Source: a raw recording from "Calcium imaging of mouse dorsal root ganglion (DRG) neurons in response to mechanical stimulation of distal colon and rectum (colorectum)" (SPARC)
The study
The authors keep the mouse colorectum, spinal nerves and T12 to S1 DRGs connected in a superfused chamber (32–34°C), stimulate the colorectum mechanically and then chemically, and record which DRG neurons respond and where they lie.

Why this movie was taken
It is one of many recordings made to survey colorectal afferents across ganglia. It shows the L1 DRG of a 25.8-week male, zymosan group (treatment not detailed in the record). VGLUT2 sensory neurons express the calcium sensor GCaMP6f (brighter when calcium rises). The stimulus, read from the file name, is probably graded colorectal distension (15 to 60 mmHg steps); onset times are not recorded. Only a small share of a ganglion's neurons serve the colon. Top: widefield fluorescence, reduced in size. Bottom: same field, aligned, showing each spot's rise over baseline relative to its surroundings (black none, white 4%), lightly smoothed; field-wide changes are hidden, and movement, focus shifts or debris can light it up. 175 frames, 0 to 34.8 s, one kept in 12, so brief events can be missed. Scale not recorded.

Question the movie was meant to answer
Do any neurons in this ganglion change their calcium signal during the stimulus, and if so where and when?

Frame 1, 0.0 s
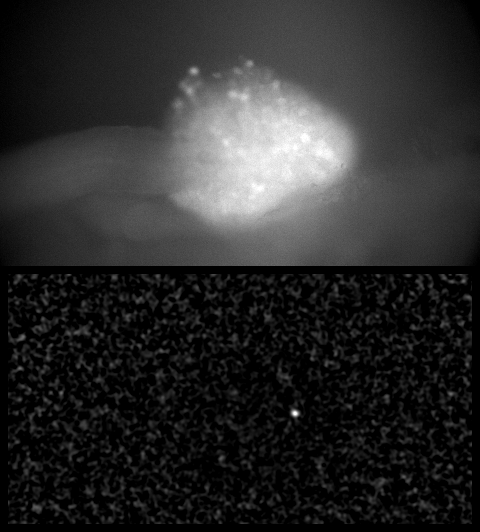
The L1 ganglion packs together the cell bodies of sensory neurons, each with one axon that splits toward a peripheral target and the spinal cord. Colonic afferents reaching L1 generally travel in the lumbar splanchnic nerves. Stretch of the gut wall opens mechanosensitive channels in their endings and triggers spikes; when spikes invade the soma, voltage-gated calcium channels open and GCaMP6f brightens. The soma therefore reports traffic from a distant organ, without synaptic relay in the ganglion. Distension, if that is the stimulus here, would test which few neurons carry this input; zymosan, often used to inflame or sensitise the colon, might alter their excitability.

The ganglion is a bright dome of overlapping somata, with separate cell bodies resolved along one margin and a dimmer nerve or root trunk leaving it. That resting glow shows indicator expression and tissue background, not firing. Nearly all neurons are at baseline, but one soma-sized spot inside the ganglion is already well above its own baseline, so one neuron probably holds raised calcium. It may be spontaneously active or answering a stimulus already under way; with unknown onset, one frame cannot distinguish these, nor identify it as a colonic afferent.

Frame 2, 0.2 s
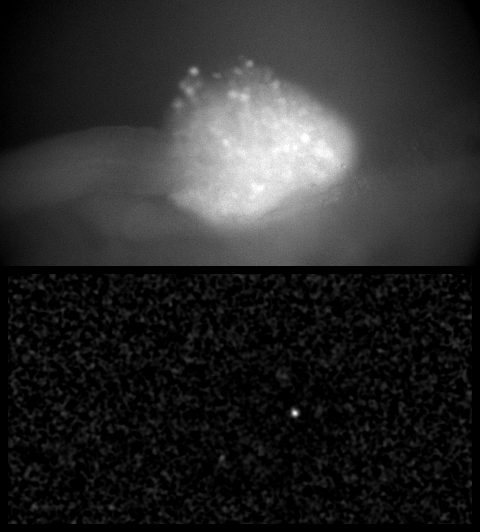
The same single neuron still holds its calcium well above baseline 0.2 s later, slightly lower but in the same place. Its persistence in one fixed, soma-sized spot makes a momentary noise fluctuation unlikely and fits a real intracellular signal.

It does not yet show ongoing firing. GCaMP6f in mouse sensory somata usually needs 1 to 2 s to return to baseline (PMC6513768), so either residual calcium from earlier spikes or continued spiking could give this picture. A second, fainter spot toward the ganglion's lower edge appears in both frames and now stands clear of the background, at a little under a third of the first cell's signal, so it is probably another neuron with slightly raised calcium. The rest of the ganglion shows no clear recruitment over this interval.

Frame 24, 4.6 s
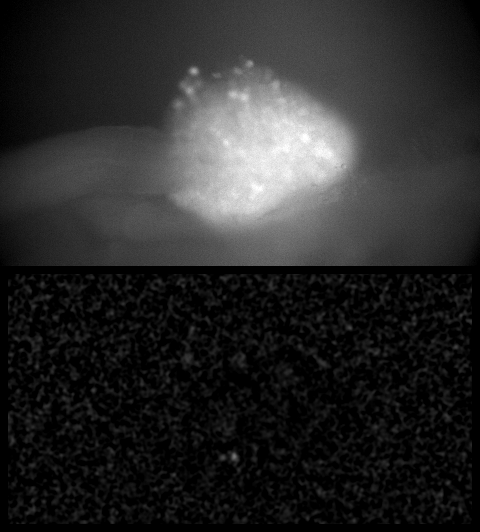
Four sensory neurons gain calcium within about the first second and then go separate ways. The first neuron dips slightly, rises again at 0.8 to 1.2 s, which points to renewed spiking rather than decay of an old signal, and is lost in the background by 3.2 s. The lower-edge candidate proves a strong responder: its soma climbs from 0.6 s, sits at the top of the display range from 1.2 to 2.2 s, so its true peak is hidden, then falls steadily to a faint signal by 4.6 s. A close neighbour begins rising at 1.0 s, peaks at 3.2 s, dips at 4.0 s and rises again by 4.4 s. A third lower-edge soma, farther from the trunk, holds a modest signal from about 0.6 s until it fades near 4 s.

The fixed, soma-sized spots and later differences in time course argue against tissue movement as the common cause. Spike bursts probably load each soma with calcium, which pumps and buffers then clear over one to two seconds. The near-coincident rises could come from shared peripheral drive, with adaptation separating the cells afterwards, or from chance overlap of independent firing; without stimulus timing, neither can be chosen.

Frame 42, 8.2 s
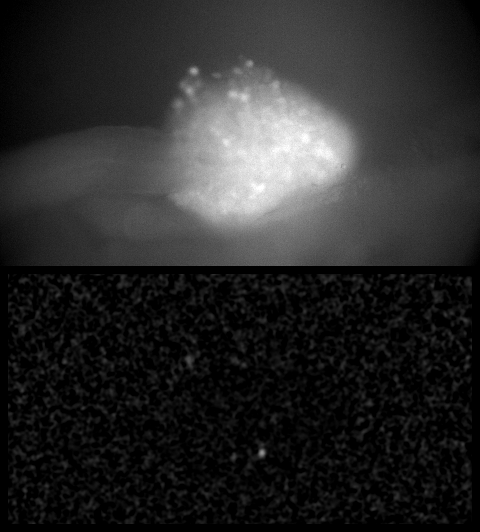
The middle lower-edge neuron fires again while its neighbours and the deeper cell take turns, so activity stays sparse and asynchronous. The soma brighter of the pair at 4.6 s falls to less than half that signal by 5.2 s without reaching background, climbs to a peak at about 7.0 s, then fades by 8.2 s. GCaMP6f usually rises within about a tenth of a second of a spike, so this slower climb suggests several spikes adding calcium faster than the cell clears it. A nearby soma is raised only from about 6.4 to 6.8 s, a brief burst. The soma farther from the trunk, active in the first seconds, goes from dark at 7.6 s to the brightest at 8.2 s; that fast rise fits a new burst.

The spot deeper in the ganglion from about 7.4 to 7.8 s lies exactly where the first active neuron lay, so that cell has probably fired again briefly.

Repeated bursts in one cell could be ongoing discharge or an afferent driven by gut wall tension; nothing here separates them. The faint, diffuse flicker at the bright, loosely packed margin may be slight movement.

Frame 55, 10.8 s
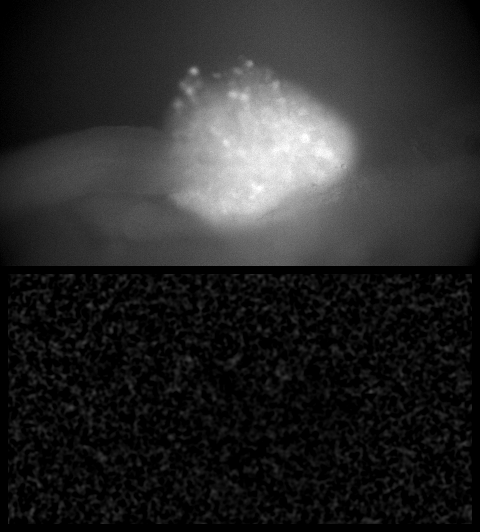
The ganglion falls quieter: the lower-edge neuron that fired at 8.2 s loses calcium and no other soma clearly takes its turn. That cell dims slightly by 8.6 s, is a trace at 9.0 to 9.2 s and merges with the background by 9.6 s, so most of its signal is gone within about 0.8 s. This probably reflects a short burst that stopped, after which pumps and mitochondria removed calcium and GCaMP6f released it. A fall this quick suggests that the longer plateaus in its neighbours included continued spiking rather than slow clearance alone. Its middle neighbour also finishes fading, reaching background by about 10 s.

The bursting cell has not reached its lowest level, though: its fluorescence stays slightly above the level it touched at 6.4 s, so some calcium, or some low-rate firing, may remain. The pause could be a gap in spontaneous discharge or a drop in drive from the periphery; without stimulus timing, neither is favoured. Nor does it prove silence, since single spikes, especially in deep somata under the ganglion's background glow, could fall below detection. A faint, diffuse patch along the loosely packed margin from 10.0 s lacks a clear soma outline and is more likely slight movement than a response.

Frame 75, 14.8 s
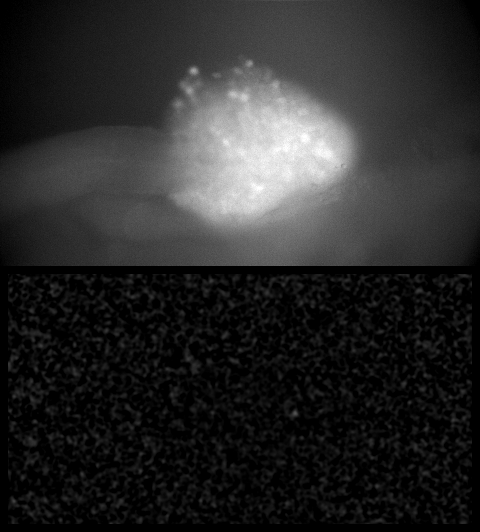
The pause ends with two already familiar neurons firing again, each with a small calcium rise, so the ganglion remains sparse. The lower-edge soma that burst at 8.2 s is raised from about 12.0 s, peaks at 12.8 s at roughly 1.3% above its reference and is back in the background by 13.6 s; a weaker second rise follows at 14.2 to 14.4 s. The deeper soma, in the position of the neuron active at the start, appears at 14.2 s, peaks at about 14.6 s at a similar size and is falling by 14.8 s. Both signals recur in the same place over consecutive frames, which favours real transients over noise.

In this kind of preparation a single spike gives a visible transient lasting 1 to 2 s (PMC6513768), so these small, brief rises probably reflect one or a few spikes each. The main rises come about 2 s apart, but the lower-edge cell's second, weaker rise overlaps the deeper cell's, so neither a shared drive nor independent spontaneous firing can be excluded. The diffuse patch along the loose margin at 14.8 s again looks more like slight movement.

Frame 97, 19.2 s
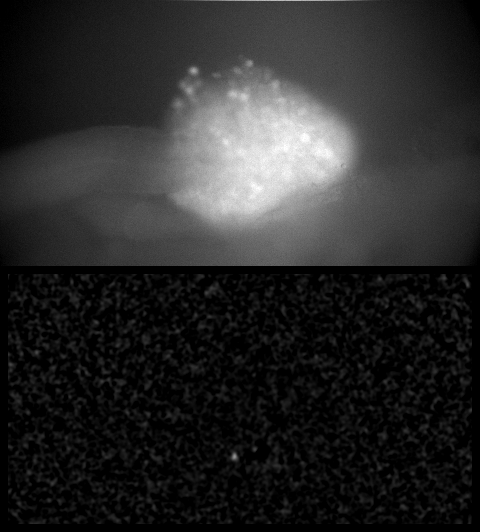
Activity passes between cells: the lower-edge neuron far from the trunk falls silent while the deeper neuron fires twice more and the middle lower-edge neuron starts up. The deeper soma clears by 15.6 s, then rises again at 17.0 to 17.6 s and at 18.2 to 18.6 s and is lost by 19.2 s. These returns to one place suggest brief, recurrent firing. The middle lower-edge neuron appears by 17.6 s and brightens to 19.2 s. A single spike would normally peak well within that time, so the climb probably reflects several spikes whose calcium adds up faster than the cell clears it.

The lower-edge neuron farther from the trunk gives a last small rise at about 15.2 s and then dims steadily, losing around 6% of its brightness relative to its surroundings by 19.2 s. The dark patch here is therefore that soma dropping below its own reference, probably because firing that had kept its calcium partly raised has stopped. The faint spot on its rim is probably not a separate neuron.

The overlap could come from a shared rise in peripheral drive, but a few intermittently active cells would also overlap by chance. Most of the ganglion shows no detectable recruitment.

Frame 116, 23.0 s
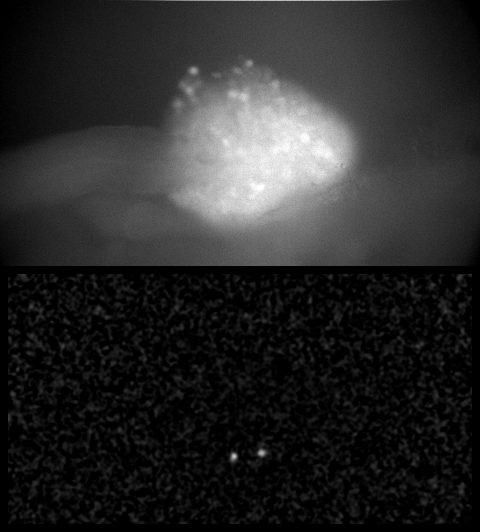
Two lower-edge neurons now hold raised calcium together, the strongest paired activity so far. The middle one, climbing since about 17.4 s, peaks around 20.4 to 21.4 s, then dips but stays well above baseline through 23.0 s. GCaMP6f in these somata usually fades within 1 to 2 s (PMC6513768), so more than five seconds of signal most likely reflects continued or repeated spiking, as in this same cell's earlier active spell from about 1 to 9 s.

The second soma, farther from the trunk, dims to its lowest level of the movie so far at about 20.6 s, starts up by 21.2 s and is strongly raised at 21.8 s, staying up afterwards; its firing has probably switched from a pause to a sustained discharge within about a second. Because it rises on the same soma-sized spot that had gone dark, the dark patch was this cell's calcium falling, not movement. The faint spot at its rim disappears as the cell recovers and was probably a by-product of the dark spot.

Sustained firing with staggered onsets would suit slowly adapting stretch afferents of different thresholds, but spontaneous discharge remains possible. The rest of the ganglion shows at most a trace of activity.

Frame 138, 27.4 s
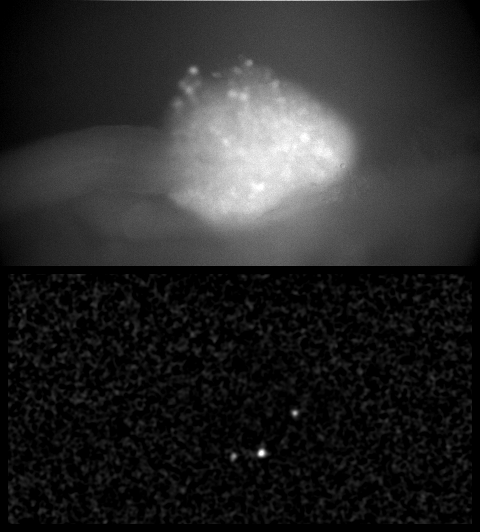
The two lower-edge neurons stop behaving alike: one keeps accumulating calcium while the other lets go, and a third cell deeper in the ganglion joins. The soma farther from the nerve trunk climbs from a moderate level at 23.0 s to a strong signal by about 24.4 s and holds it through 27.4 s, near the top of the display range, so further increases may be hidden. Such a plateau probably needs continued spiking to balance calcium clearance. Its partner nearer the trunk brightens again around 24.4 s, stays high to 26.6 s, then drops clearly by 27.4 s, as if its firing slowed or stopped.

The deeper soma is faint at 26.6 s and distinct at 27.4 s; it may be the cell that fired at 14.8 and 18.4 s.

Opposite changes in neighbouring cells argue against movement or focus as the cause. A sustained stretch could produce this through different thresholds and adaptation rates, but independent spontaneous discharge fits too. No broader recruitment is visible.

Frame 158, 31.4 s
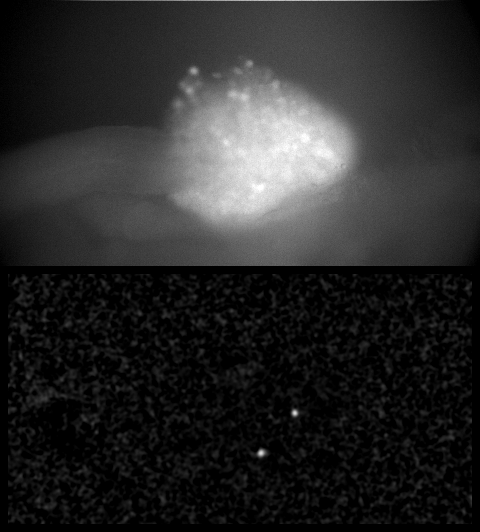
The ganglion shifts from paired lower-edge activity to sustained activity in one lower-edge neuron and one deeper neuron, while another neuron fires one clear burst. The lower-edge soma nearer the trunk keeps clearing its calcium, weak at 28.0 s and at the edge of detection from 28.8 s, so its firing has probably stopped. Its partner stays near the top of the display range to about 29.4 s, then falls by roughly a quarter by 31.4 s; clearance probably now outpaces calcium entry as its firing slows. The deeper soma stays raised throughout, with a dip at about 30.2 s, and ends brighter than at 27.4 s. More than four seconds of signal suggests repeated spiking, unlike its earlier brief transients.

Another soma, toward the loosely packed margin, is silent at 27.4 s, jumps to about 2.2% over baseline at 28.0 s, halves by about 28.4 s and is gone by 29.4 s. This fast rise and slower fall, followed over several frames, fits a real neuron firing one or a few spikes. A broad, diffuse patch near the loose margin from about 30.6 s and patches with light and dark areas over the trunk look more like slight movement.

One cell slowing while another rises argues against a single shared drive ending, though afferents adapting at different rates or independent discharge both remain possible.

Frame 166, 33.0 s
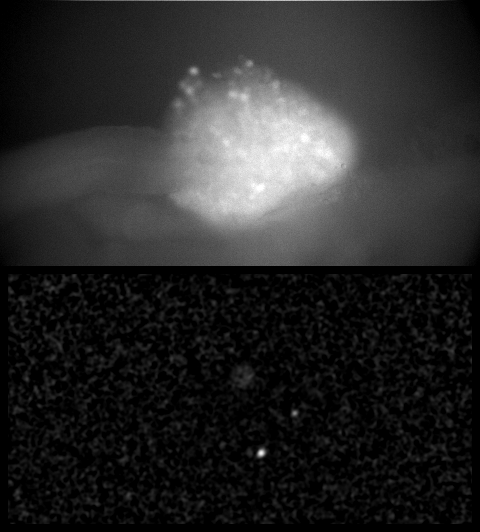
The lower-edge neuron steadies while the deeper neuron fires once more and then fades. The lower-edge cell, still well raised, regains a little calcium between 31.4 and 33.0 s, from about 2.6 to 3.0% above its reference, so its firing probably continued or picked up slightly rather than ending. The deeper soma dims to about 32.0 s, rebounds at 32.4 s and then falls again to 33.0 s, staying above baseline. The rebound points to a further short burst; the later fall suggests slower or stopped firing with residual calcium still being pumped out. These unmatched changes fit independently timed discharge, although separate afferents driven by changing wall tension could also produce them.

A wide, faint disc near the loosely packed margin, present since about 30.6 s, strengthens from 32.0 s. It is about three times as wide as the active somata and evenly bright across, so it could be a neuron below focus with its light spread by tissue, or a local shift of tissue or an out-of-focus object; nothing here decides, and it is not counted as a response. The patches over the trunk fade by about 32.2 s, as expected for a passing shift.

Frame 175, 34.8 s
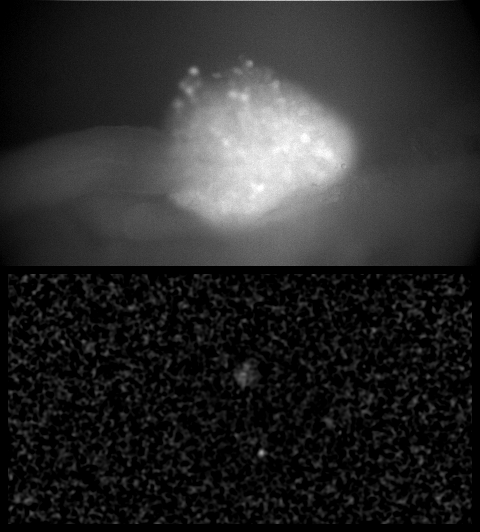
The deeper neuron nearly finishes clearing its calcium while the lower-edge neuron begins to let go of its own, so the recording ends with activity waning. The deeper soma is weak by 33.6 to 34.0 s and sinks into the background only at about 34.4 to 34.8 s, as expected if its firing had stopped and residual calcium was being pumped out. The lower-edge soma stays strong to about 33.6 s, then dims by about a third by 34.8 s, probably because its spiking has slowed again. It is still above baseline, so this need not be the end of its discharge.

The broad disc near the loosely packed margin keeps strengthening, but becomes irregular and gains a dark edge. A fixed, buried soma should not do that, so slight local movement or a drifting, out-of-focus object is the likelier cause.

Over the whole movie, at least five neurons, three of them along the lower edge, clearly change calcium, starting close together in the first second or so and then at staggered times. Whether colonic distension drove them remains unresolved without stimulus timing.

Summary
Mouse L1 sensory neurons carry signals from peripheral tissues to the spinal cord. Spikes that invade the soma open calcium channels, so GCaMP6f reports traffic from distant endings. Activity here is sparse and mostly staggered, while most somata show no detectable change.

A deeper neuron is active at 0 s. At about 1 s it brightens again as three lower-edge neurons rise, the one nearest the trunk giving the largest signal at 1.2 to 2.2 s and fading after about 4.6 s. The middle lower-edge neuron stays active to about 9 s; the one farthest from the trunk bursts at 8.2 and 12.8 s; the deeper neuron gives brief transients at 7.6, 14.6, 17.4 and 18.4 s. From 17.4 s the middle neuron holds raised calcium, fading by 28.8 s. The far neuron falls to its lowest level at 20.6 s, switches on at about 21.2 s, peaks near 28 s and is fading at 34.8 s. A neuron toward the loose margin fires once at 28.0 s, and the deeper neuron is active again from 26.4 to about 34 s. Long plateaus probably reflect repeated spiking, and falls reflect calcium clearance.

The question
Partly answered. Yes, at least five somata change their calcium convincingly: three along the lower edge, one deeper toward the end away from the trunk, and one toward the loose margin. Frames at 1.2, 8.2, 20.8, 25.0 and 28.0 s show them; a sixth soma gave one brief signal at 6.6 s. Fixed positions and opposite time courses favour real calcium changes over movement. The broad patch near the loose margin at 34.8 s does not count as a response.

The movie cannot show that distension caused this. Stimulus onset is unknown, and no series of regular steps stands out; related experiments used four 5 s pressure steps (PMC6513768). In three other recordings of this ganglion, one probably distension and two labelled mucosal shear, the middle and far lower-edge neurons also switch on and off, at differing times. Their activity is therefore not specific to this stimulus and may be ongoing. The nearest-trunk and deeper neurons are silent in all three, including one in closely matching focus, so they are better candidates for a response, though one trial cannot prove it. None can be identified as a colonic afferent, and effects of zymosan cannot be judged from one ganglion.

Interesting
1. The far lower-edge neuron's own fluorescence falls about 6% relative to its surroundings between 15 and 20.6 s, over a soma-sized spot, before its long plateau. Its reference level probably includes ongoing firing, so the dip looks like a true pause. Confidence is moderate to high that its calcium fell, lower that spiking stopped entirely. Blocking the nerve with lidocaine, which revealed the true baseline of spontaneously active sensory neurons in another ganglion (PMC11017743), would test this.

2. The middle lower-edge neuron is active early, pauses, then fires for seconds in all four recordings, with the restart at about 13 to 24 s. It could be a slow spontaneous rhythm, or drive from gut contractions or from the recording routine itself. In unstimulated mouse L4 ganglia about 5% of sensory neurons show such fluctuations (PMC5898788). I am fairly sure it is one cell, but unsure of the cause. Recordings without any stimulus, synchronised pressure records and cutting the peripheral nerve would separate these.

3. Four neurons gain calcium within about a second near 1 s, then diverge. A shared drive with different adaptation, or chance overlap of independent cells, could explain it; satellite glial coupling is a more speculative alternative. Confidence is low with so few cells. Retrograde tracing from the colon, repeated distensions and gap-junction blockers would help.

